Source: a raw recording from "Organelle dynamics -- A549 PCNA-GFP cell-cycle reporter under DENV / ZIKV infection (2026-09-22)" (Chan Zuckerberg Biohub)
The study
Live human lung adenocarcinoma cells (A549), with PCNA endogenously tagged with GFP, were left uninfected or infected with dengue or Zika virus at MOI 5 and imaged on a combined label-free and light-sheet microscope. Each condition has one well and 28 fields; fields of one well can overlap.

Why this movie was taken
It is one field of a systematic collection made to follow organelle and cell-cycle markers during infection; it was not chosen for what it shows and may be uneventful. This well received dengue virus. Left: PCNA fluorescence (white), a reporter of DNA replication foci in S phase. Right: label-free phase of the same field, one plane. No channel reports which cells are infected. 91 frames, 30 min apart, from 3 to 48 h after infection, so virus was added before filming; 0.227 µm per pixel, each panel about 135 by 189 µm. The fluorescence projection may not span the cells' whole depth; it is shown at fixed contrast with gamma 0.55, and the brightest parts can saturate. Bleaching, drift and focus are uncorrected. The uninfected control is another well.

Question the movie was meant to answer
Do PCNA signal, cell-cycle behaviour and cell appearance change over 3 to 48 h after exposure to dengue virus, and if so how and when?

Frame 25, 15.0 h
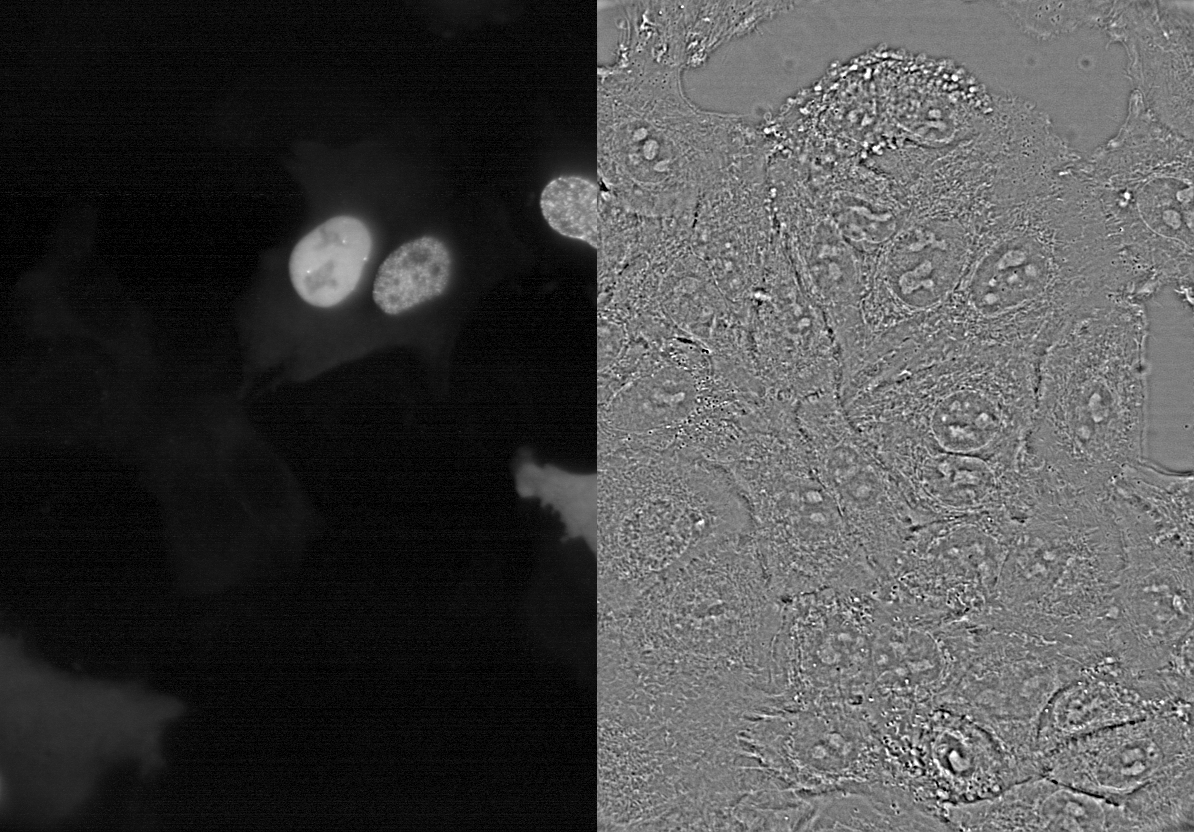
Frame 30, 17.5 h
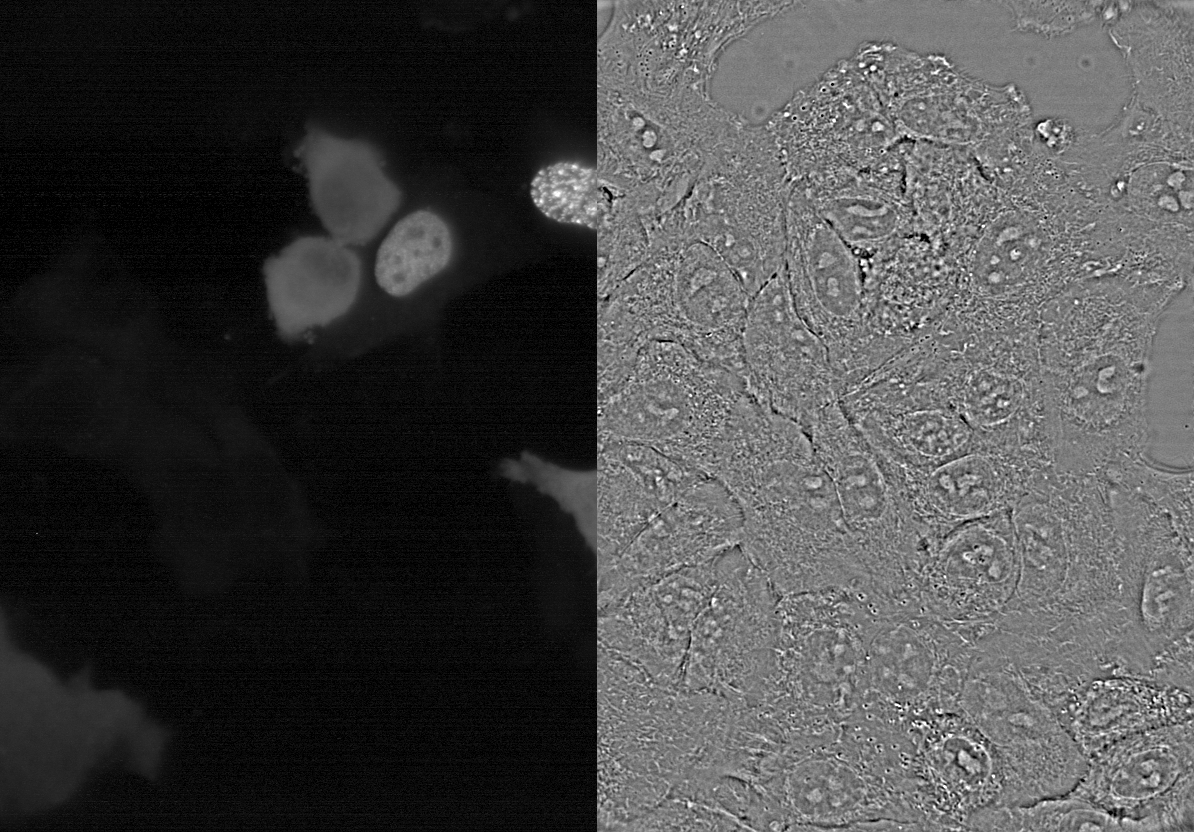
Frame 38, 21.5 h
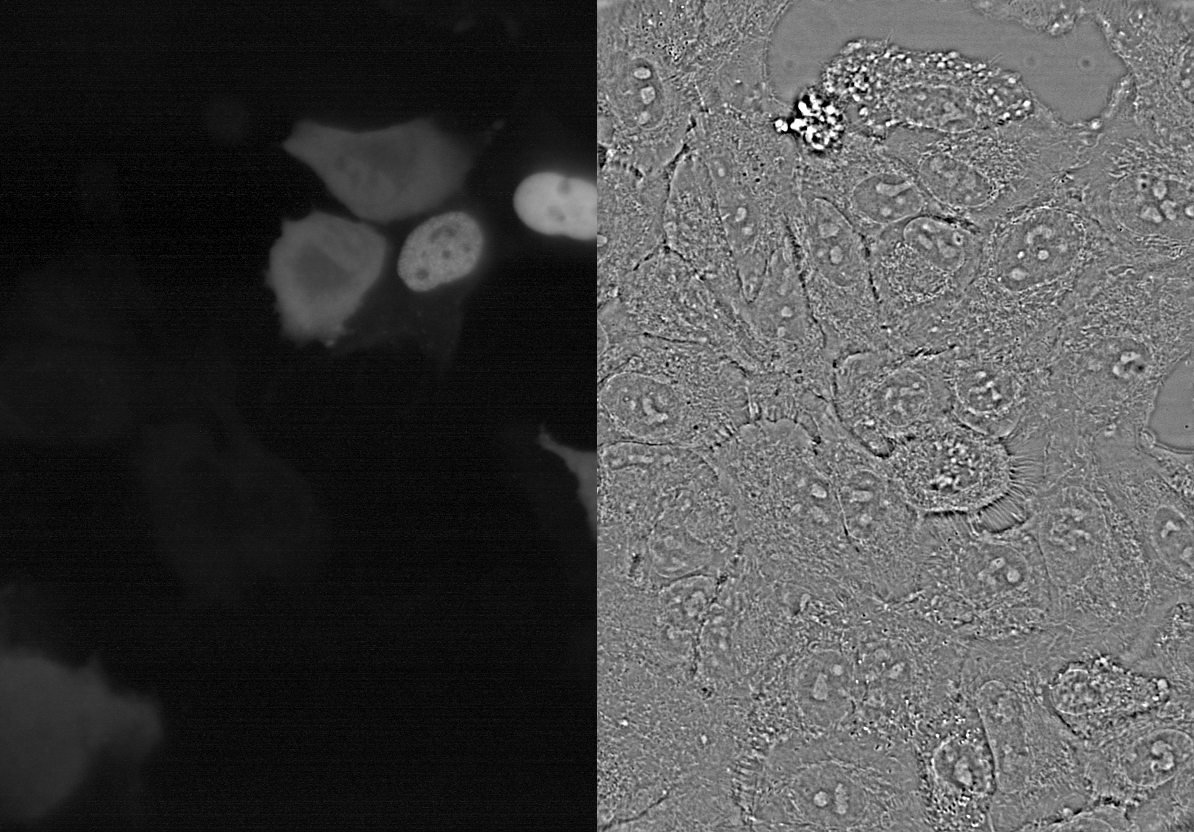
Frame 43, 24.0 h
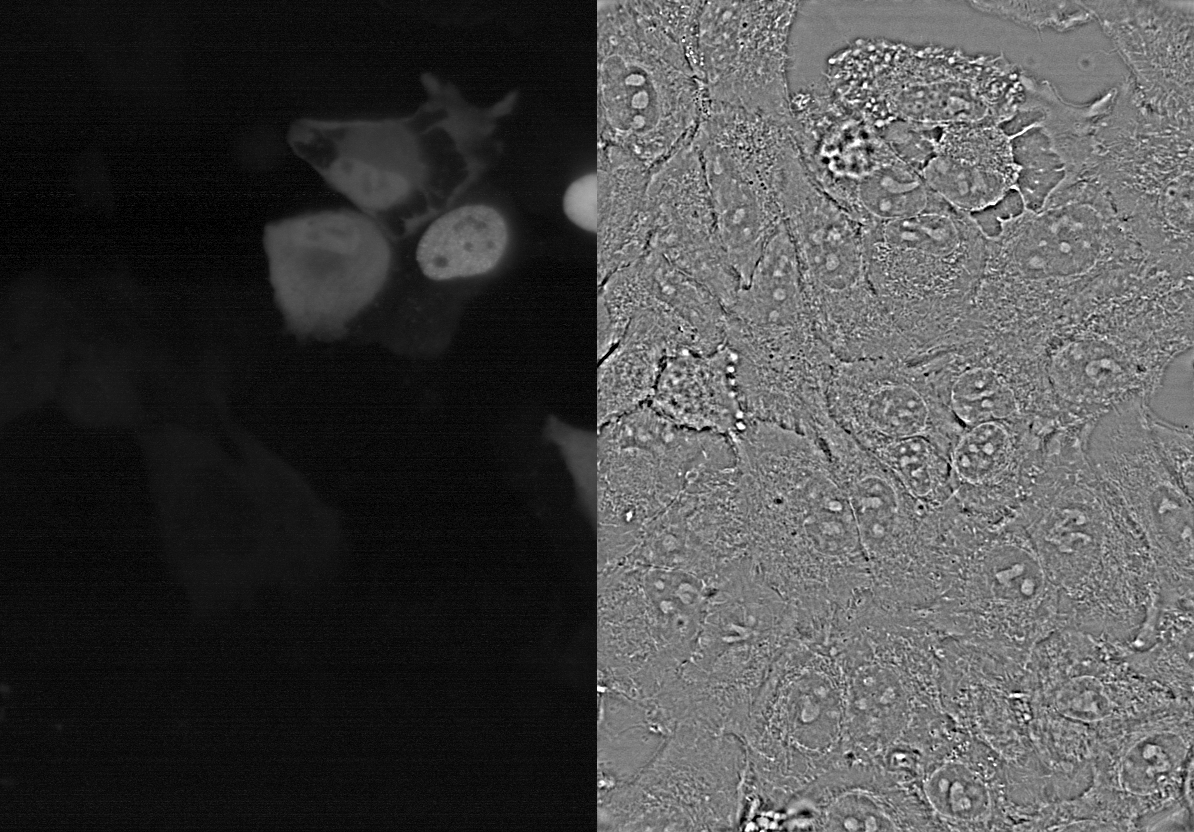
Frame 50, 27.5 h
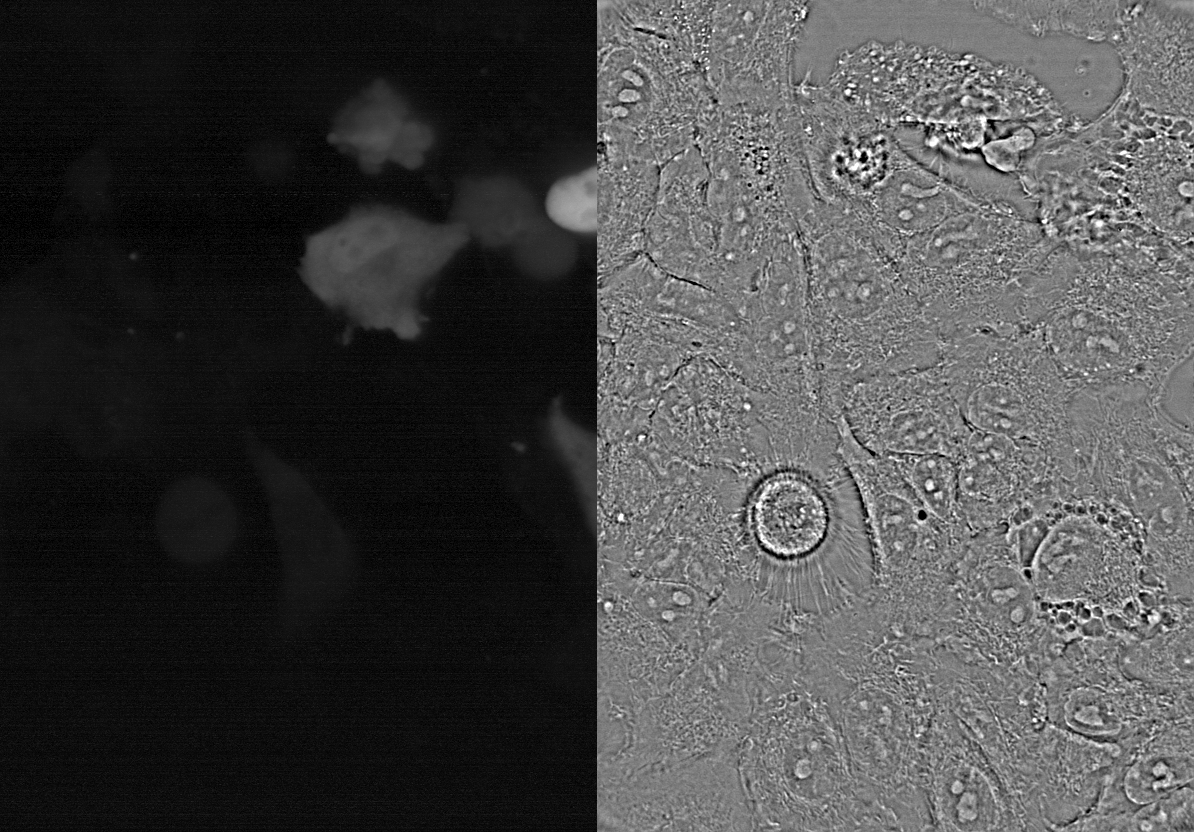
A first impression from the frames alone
After an apparently normal mitosis, both daughters fail to rebuild a strong nuclear PCNA pool for 10 to 13 h, then die. Seen: PCNA spreads through the mother at mitosis. In both daughters the nucleus is then darker than the cytoplasm at 18 h and only slightly enriched by about 27 h, although the cells have respread and nucleoli are visible. In the same hours the neighbour and the lobed-nucleus cell, which have not divided, keep strongly nuclear PCNA. Established: PCNA re-enters nuclei after the envelope reforms, and dengue protease is reported to degrade nucleoporins. Inference: the defect may lie in rebuilding import-competent nuclei after mitosis. Undivided nuclei could hide the same import fault because their PCNA was already inside. Leaky micronucleated envelopes, cytoplasmic retention of PCNA or inherited damage would also fit. Both sisters behave alike, which favours a cause present in the mother, but this is one lineage.

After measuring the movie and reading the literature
After division, daughter nuclei stay short of PCNA
In one dividing cell of a dengue-exposed well, both daughters held no more than about 1.1 times as much PCNA (a DNA-replication protein) in the nucleus as around it for five hours, and recovered only partly before dying 11 to 14 hours after division.

One tagged cell in the dengue-exposed well leaves S phase and divides between 16.5 and 17 h. In both daughters, 2 of 2, nuclear PCNA returned slowly: 0.81 and 1.00 times the cytoplasm at 1.2 h, about 1.1 at 5.2 h, later peaks of 1.4 and 1.76, then death 13.8 and 10.8 h after division. An undivided neighbour kept its PCNA almost wholly nuclear, so bleaching, focus and display are excluded. That neighbour also died, so death does not follow specifically from division.

The stills mislead in one respect: from about 20 h the darkest patch in the lower daughter is a granular organelle mass beside the true nucleus. At 18-19 h the nucleus itself is darker. The event is slow recovery, not failure.

What is not established comes first. No marker shows infection; import was not measured; pores and envelopes were not labelled; only projections were available, which can mix cytoplasm into a nuclear reading and may account for part of the low ratios. The two other dengue movies did not repeat it: one division at about 10 h gave 1.6-2.0 and was 1.86 at 7.8 h; the other, at about 15 h, gave 1.3-1.4 in one daughter and 1.6-2.3 in its sister within 2.2 h, lower than most uninfected daughters but not below 1.

The Zika movie did: a pair born at 35 h stayed at 0.86-1.27 to 3.2 h and 1.16-1.35 at 6-11 h, in flat cells that were still attached at 48 h. Zika divisions at 8 and 21.5 h recovered to 2.5-3.5 by 6-8 h, although one cut-off daughter was 1.3 at 1.8 h. Among daughters followed at least 4.8 h, 4 of 8 from exposed wells were below 1.4 past 5 h, against 0 of 7 uninfected; as divisions this is 2 of 5 against 0 of 4, too few to decide.

Uninfected cells speak against a virus-only reading. In one piled-up cluster a daughter was 0.98 at 2.2 h, reaching 1.9 by 6.2 h, and another pair was at 1.1-1.4, still 1.2 when filming ended at 3.2 h. One ordinary uninfected daughter also fell from 4.2 to 1.8 at 4.8 h, a measure of how unstable the ratio is.

I infer, at about 35%, that nuclei rebuilt in already impaired cells accumulate PCNA poorly; ordinary variation and stress are as likely. Blocking pore assembly at mitotic exit gives a similar but complete defect (PMC11429855), and dengue reduces nucleoporins (PMC7354628); neither shows this. Scoring every division in the 84 fields in 3D, with crowding and infection state, would settle it.

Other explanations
(1) Cell-to-cell variation, crowding, or light/stress effects without virus, about 35%. For: uninfected daughters at 0.98 at 2.2 h and 1.1-1.4 through 3.2 h; 2 of 5 versus 0 of 4 divisions is not significant. Against: the one of these that could be followed reached 1.9 at 6.2 h; the others were cut off by the end of filming.
(2) Projection mixing cytoplasm above and below the nucleus, about 15% as whole cause, probably contributing. For: daughters round and thick at first; ratio near 1 is what mixing would give. Against: both pairs respread and stay low; respread controls reach 2-9; at frames 31-33 the nucleus is darker than its surroundings. Needs the 3D stack.
(3) Leaky envelope or slow dying, about 10%. For: both daughters here die; the Zika mother's ratio fell from 3.1 to 1.9-2.3 before rounding, though this may be prophase. Against: blebbing comes only 11-14 h after division; Zika pair persists.
(4) Cytoplasmic retention, active export, or a quiescent low-PCNA state, about 5%. Cytoplasmic signal remains plentiful, but retention is untested.
Misreading the organelle mass as nucleus accounts for part of the later dark area only.

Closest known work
Nearest opened: PMC11429855 (passages). Degrading Nup93 or RanGAP1 before mitotic exit gives daughter nuclei that never accumulate an NLS reporter, while controls import it by 5 h. Same kind of phenotype; no virus, engineered cells, different cargo, complete block rather than slow recovery.
PMC7354628 (opened, passages): dengue and Zika infection reduce nucleoporins (Nup153, Nup98 and Nup62 for dengue at 24 h), with NS2B3 implicated; Huh-7 cells, blots and fixed imaging; the passages read show no division or PCNA.
Not opened, abstracts only: PMC13561880 and preprint PMC12440036 (Nup62 loss in mitosis arrests pore assembly); PMC9168989 (SARS-CoV-2 M protein reallocates PCNA); PMC5180086 (Zika and mitotic abnormalities in neural progenitors); PMC5069676 (PCNA export in leukaemia cells).
What is left as new: the live description, in two sister pairs from virus-exposed wells, of slow nuclear PCNA recovery after division beside undivided cells that stay nuclear. A viral cause is not shown.

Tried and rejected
Brightest-spot discs: all main values given above; conclusion unchanged for the first 5 h, weaker for the upper daughter later. A check controls used that disc, a check cells were hand-placed, so the two sets are not strictly alike. Whole-cell integrated signal failed because masks merged with neighbours. One uninfected division (first movie frame 25 of C_2_0112) was seen but not measured; by eye the nuclei were brighter than cytoplasm within 1-2 h. Dim cells were not scored: no nuclear PCNA pool above background.

